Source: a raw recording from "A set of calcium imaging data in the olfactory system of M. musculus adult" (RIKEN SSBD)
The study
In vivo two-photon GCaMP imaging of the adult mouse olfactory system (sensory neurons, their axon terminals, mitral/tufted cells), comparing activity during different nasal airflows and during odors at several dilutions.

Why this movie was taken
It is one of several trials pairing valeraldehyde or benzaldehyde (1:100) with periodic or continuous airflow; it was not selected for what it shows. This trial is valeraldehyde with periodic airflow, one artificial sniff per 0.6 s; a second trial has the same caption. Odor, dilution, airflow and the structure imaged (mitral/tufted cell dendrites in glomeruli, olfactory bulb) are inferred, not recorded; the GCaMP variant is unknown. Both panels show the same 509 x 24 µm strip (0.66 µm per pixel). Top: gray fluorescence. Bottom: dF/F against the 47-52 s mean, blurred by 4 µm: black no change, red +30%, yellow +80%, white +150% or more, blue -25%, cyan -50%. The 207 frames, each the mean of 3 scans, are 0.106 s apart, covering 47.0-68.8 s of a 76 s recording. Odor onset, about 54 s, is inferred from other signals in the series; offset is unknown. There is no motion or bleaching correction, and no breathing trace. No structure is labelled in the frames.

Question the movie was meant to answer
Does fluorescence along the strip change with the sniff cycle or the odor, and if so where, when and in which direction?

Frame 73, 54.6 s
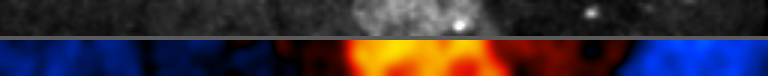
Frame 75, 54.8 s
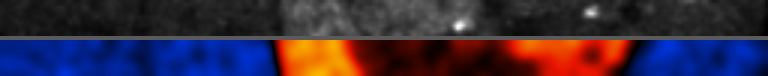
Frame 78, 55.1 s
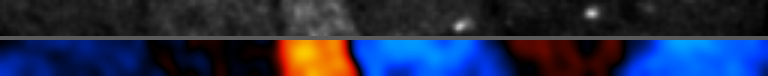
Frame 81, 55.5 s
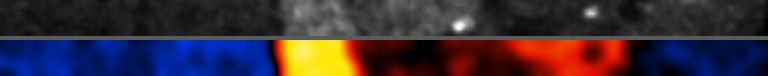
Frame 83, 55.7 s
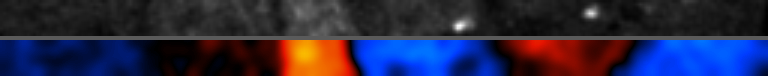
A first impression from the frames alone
Two distant areas lose airflow drive in the same first odor sniff and regain it in the same later sniff, while the excited glomeruli follow other time courses. Seen in frames: at 54.6 s the outer glomerulus and the weak region are both below their means in the frame where the inner glomerulus peaks, and before the narrow strip and most of the gap neuropil respond. Both stay low at 57.9 and 60.0 s and are raised at 60.7 s. From the notes, the outer glomerulus keeps a swing of about 17 points (-10 to -27%) against about 50 before odor, with almost unchanged troughs, so roughly a third of its airflow signal remains. Inference: the narrow strip's response has faded and the inner glomerulus's large first response is over while suppression persists, so neither is likely to be its sole driver. Only the gap neuropil has a similarly sustained time course, and it does not border the weak region. The early start and shared release fit a common cause such as odor reducing sensory-neuron activity in the nose (odor inhibition of sensory neurons is established), or broad presynaptic inhibition, better than simple neighbour-to-neighbour inhibition.

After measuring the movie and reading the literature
Odor damps one glomerulus's response to air puffs
In one field of view of a mouse olfactory bulb, one patch lost about 60% of its rhythmic response to air puffs in all 20 valeraldehyde sniffs of two trials; a second, distant patch dimmed in the same sniffs, but sharing the odor's start and stop does not show a common cause, and the cause was not tested.

The cause was not tested: these movies show mitral/tufted signals only, from what appears to be one field of view, with inferred stimulus times. I asked whether two distant patches lose their response to artificial sniffs together during valeraldehyde, and whether one cause follows.

The loss in the outer glomerulus is seen in 20 of 20 odor sniffs over two trials. Its peak falls from about +24% to -9 or -10% and returns to +22 or +23%; the gray panel shows the same 60% loss of swing, evenly along the glomerulus. Averaging, color scaling, movement or bleaching cannot easily produce this. The troughs also drop slightly, in 19 of 20 sniffs.

The weak region is dimmed in the same 20 sniffs, but by 11-12% at first and 3-4% at the end, then overshoots. More than half of all columns dim in the first odor sniff, and the gap neuropil responds in the same frame as the outer glomerulus, contrary to the first reader. The shared release falls at inferred odor offset: ten pulses in each continuous-flow trial, ten suppressed sniffs here. A shared start and stop is what any two odor effects would show.

Benzaldehyde separates the pair: weak is suppressed in 20 of 20 sniffs, outer excited in 20 of 20. Within valeraldehyde they do not covary from sniff to sniff (r about -0.46, not significant with ten sniffs). Two results go against full independence. With continuous flow and valeraldehyde, outer, weak and wide share nearly one waveform (r = 0.83-0.95). With benzaldehyde, weak and outer means move in exact opposition (r = -0.99 in both trials).

I favor two suppressions on one odor clock, at about 65%. The nose-versus-bulb question stays open. Odor inhibition of the sensory neurons would suit the flat loss, yet with continuous flow the same odor raises the outer glomerulus in 9 of 10 pulses. The distance between the areas does not exclude bulb inhibition, which one study finds at similar rates up to 1 mm.

The nearest paper opened, PMC8059884, already reports suppressed mitral/tufted glomeruli. What remains is one example of odor removing an airflow rhythm. The likely source, Iwata 2017, could not be opened and may plot these trials.

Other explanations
1. One common cause for both areas (first reader). For: onset within one frame, same release, shared waveform in 116. Against: the benzaldehyde dissociation in 2 of 2 trials, different within-odor courses, no per-sniff covariation. One odor could still have a cause another lacks, so it is not excluded. About 20%.
2. Odor inhibition or antagonism in the sensory neurons feeding outer. For: flat loss over 10 sniffs in 2 of 2 trials. Against: under continuous flow the same odor raises outer above 3 SD in 9 of 10 pulses and dips it below 3 SD in only 2 of 10, so valeraldehyde is not simply inhibitory there. Untested.
3. Bulb inhibition driven by inner or gap. For: inner leads outer by one frame in the first odor sniff; in 116 inner rises 120-130% per pulse before the outer, weak and wide dips; gap stays excited through the window and borders outer. Against: inner in periodic flow changes little after sniff 1 (mean 3-10 points above before odor in most sniffs), though air also drives it. Untested.
4. Phase shift rather than lost amplitude in outer: phase moves only 16-23 degrees and peaks fall in 20 of 20 sniffs: rejected as main cause.
5. Motion, focus, bleaching, hemodynamics: fast onset, repetition, recovery, stable spots and opposite signs in neighbors argue against. Under 3%.
6. Projection, averaging or excerpting. Three scans are averaged to 0.106 s, 5.65 frames per sniff, so peaks are blunted, but equally before and during odor, and the per-sniff loss has no beat. The gray panel shows the same loss without dF/F scaling. Excerpting 47-68.8 s includes both edges. Detector offset is not subtracted, so percentages are underestimates; out-of-focus light could lend weak part of a neighbor's signal. Cannot produce outer's loss; could affect weak's small amplitude and latency.

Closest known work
Nearest: PMC8059884 (opened): glutamate and calcium imaging of M/T glomeruli; suppressive calcium in 1.8% of glomerulus-odor pairs in anesthetized and 21% in awake mice, in awake mice with similar prevalence in the glutamate signal; little evidence for widespread inhibition around excited glomeruli. Same: odor suppression of M/T glomerular calcium. Left as new, relative to the passages read: the loss of an airflow-alone rhythm in one glomerulus, with two odors and two airflow modes in one field.
PMC6597857 (opened, passages): cites prior reports that about a third of M/T cells show odor suppression of ongoing activity; suppression linked to clean-air inhalation also seen. Differs: single inhalations.
PMC11908152 (opened, passages): suppressed M/T glomeruli in awake mice, suppression growing with excitation. Differs: concentration series, no airflow comparison seen.
PMC6367436 (opened, passages): sparse lateral inhibition at similar rates up to 1 mm, so >300 µm does not argue against bulb inhibition. Differs: optogenetics.
PMC7335155 (opened, passages): odor-mixture antagonism and inhibitory responses in OSNs. Differs: odor against odor.
PMC7378796 (opened, passages): sniff-locked OSN and M/T activity. Differs: that passages read do not treat odor suppressing it.
Not opened: Iwata 2017, Inagaki 2020, Economo 2016; PMC4299258 unavailable.

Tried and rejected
- Shared cause from covariation: not significant in valeraldehyde by any version. Weak loss against outer swing loss in benzaldehyde is near zero (-0.08, -0.03), but the means are locked inversely (r = -0.99).
- Frame-level detrended weak against outer: -0.63, -0.76 (119, 118), +0.59, +0.68 (114, 115), +0.92 (116), -0.85 (112). The sign changes with condition; sniff phase contributes, so not used as evidence either way.
- Gap and inner as drivers: gap against weak loss -0.92, -0.91 in valeraldehyde but +0.65, +0.61 in benzaldehyde; inner against outer loss +0.89 in 119, dominated by sniffs 1-2. Not used.
- Strip as sole driver of weak: see best explanation; fails in benzaldehyde periodic.
- Floor sparing in outer: withdrawn after checks (troughs lower in 19 of 20 sniffs).
- Disinhibition of weak after benzaldehyde: swing rises from about 10 to 46 points as outer falls silent and anticorrelates with inner (r = -0.62, -0.80), but inner was silent earlier without it and weak against outer is +0.4. Rebound fits equally; not claimed.
- Absolute brightness across movies: baselines differ, not compared.
- Gap rise detection in 119, 118 and 114 gives false peaks outside odor; only continuous-flow pulse counts used.

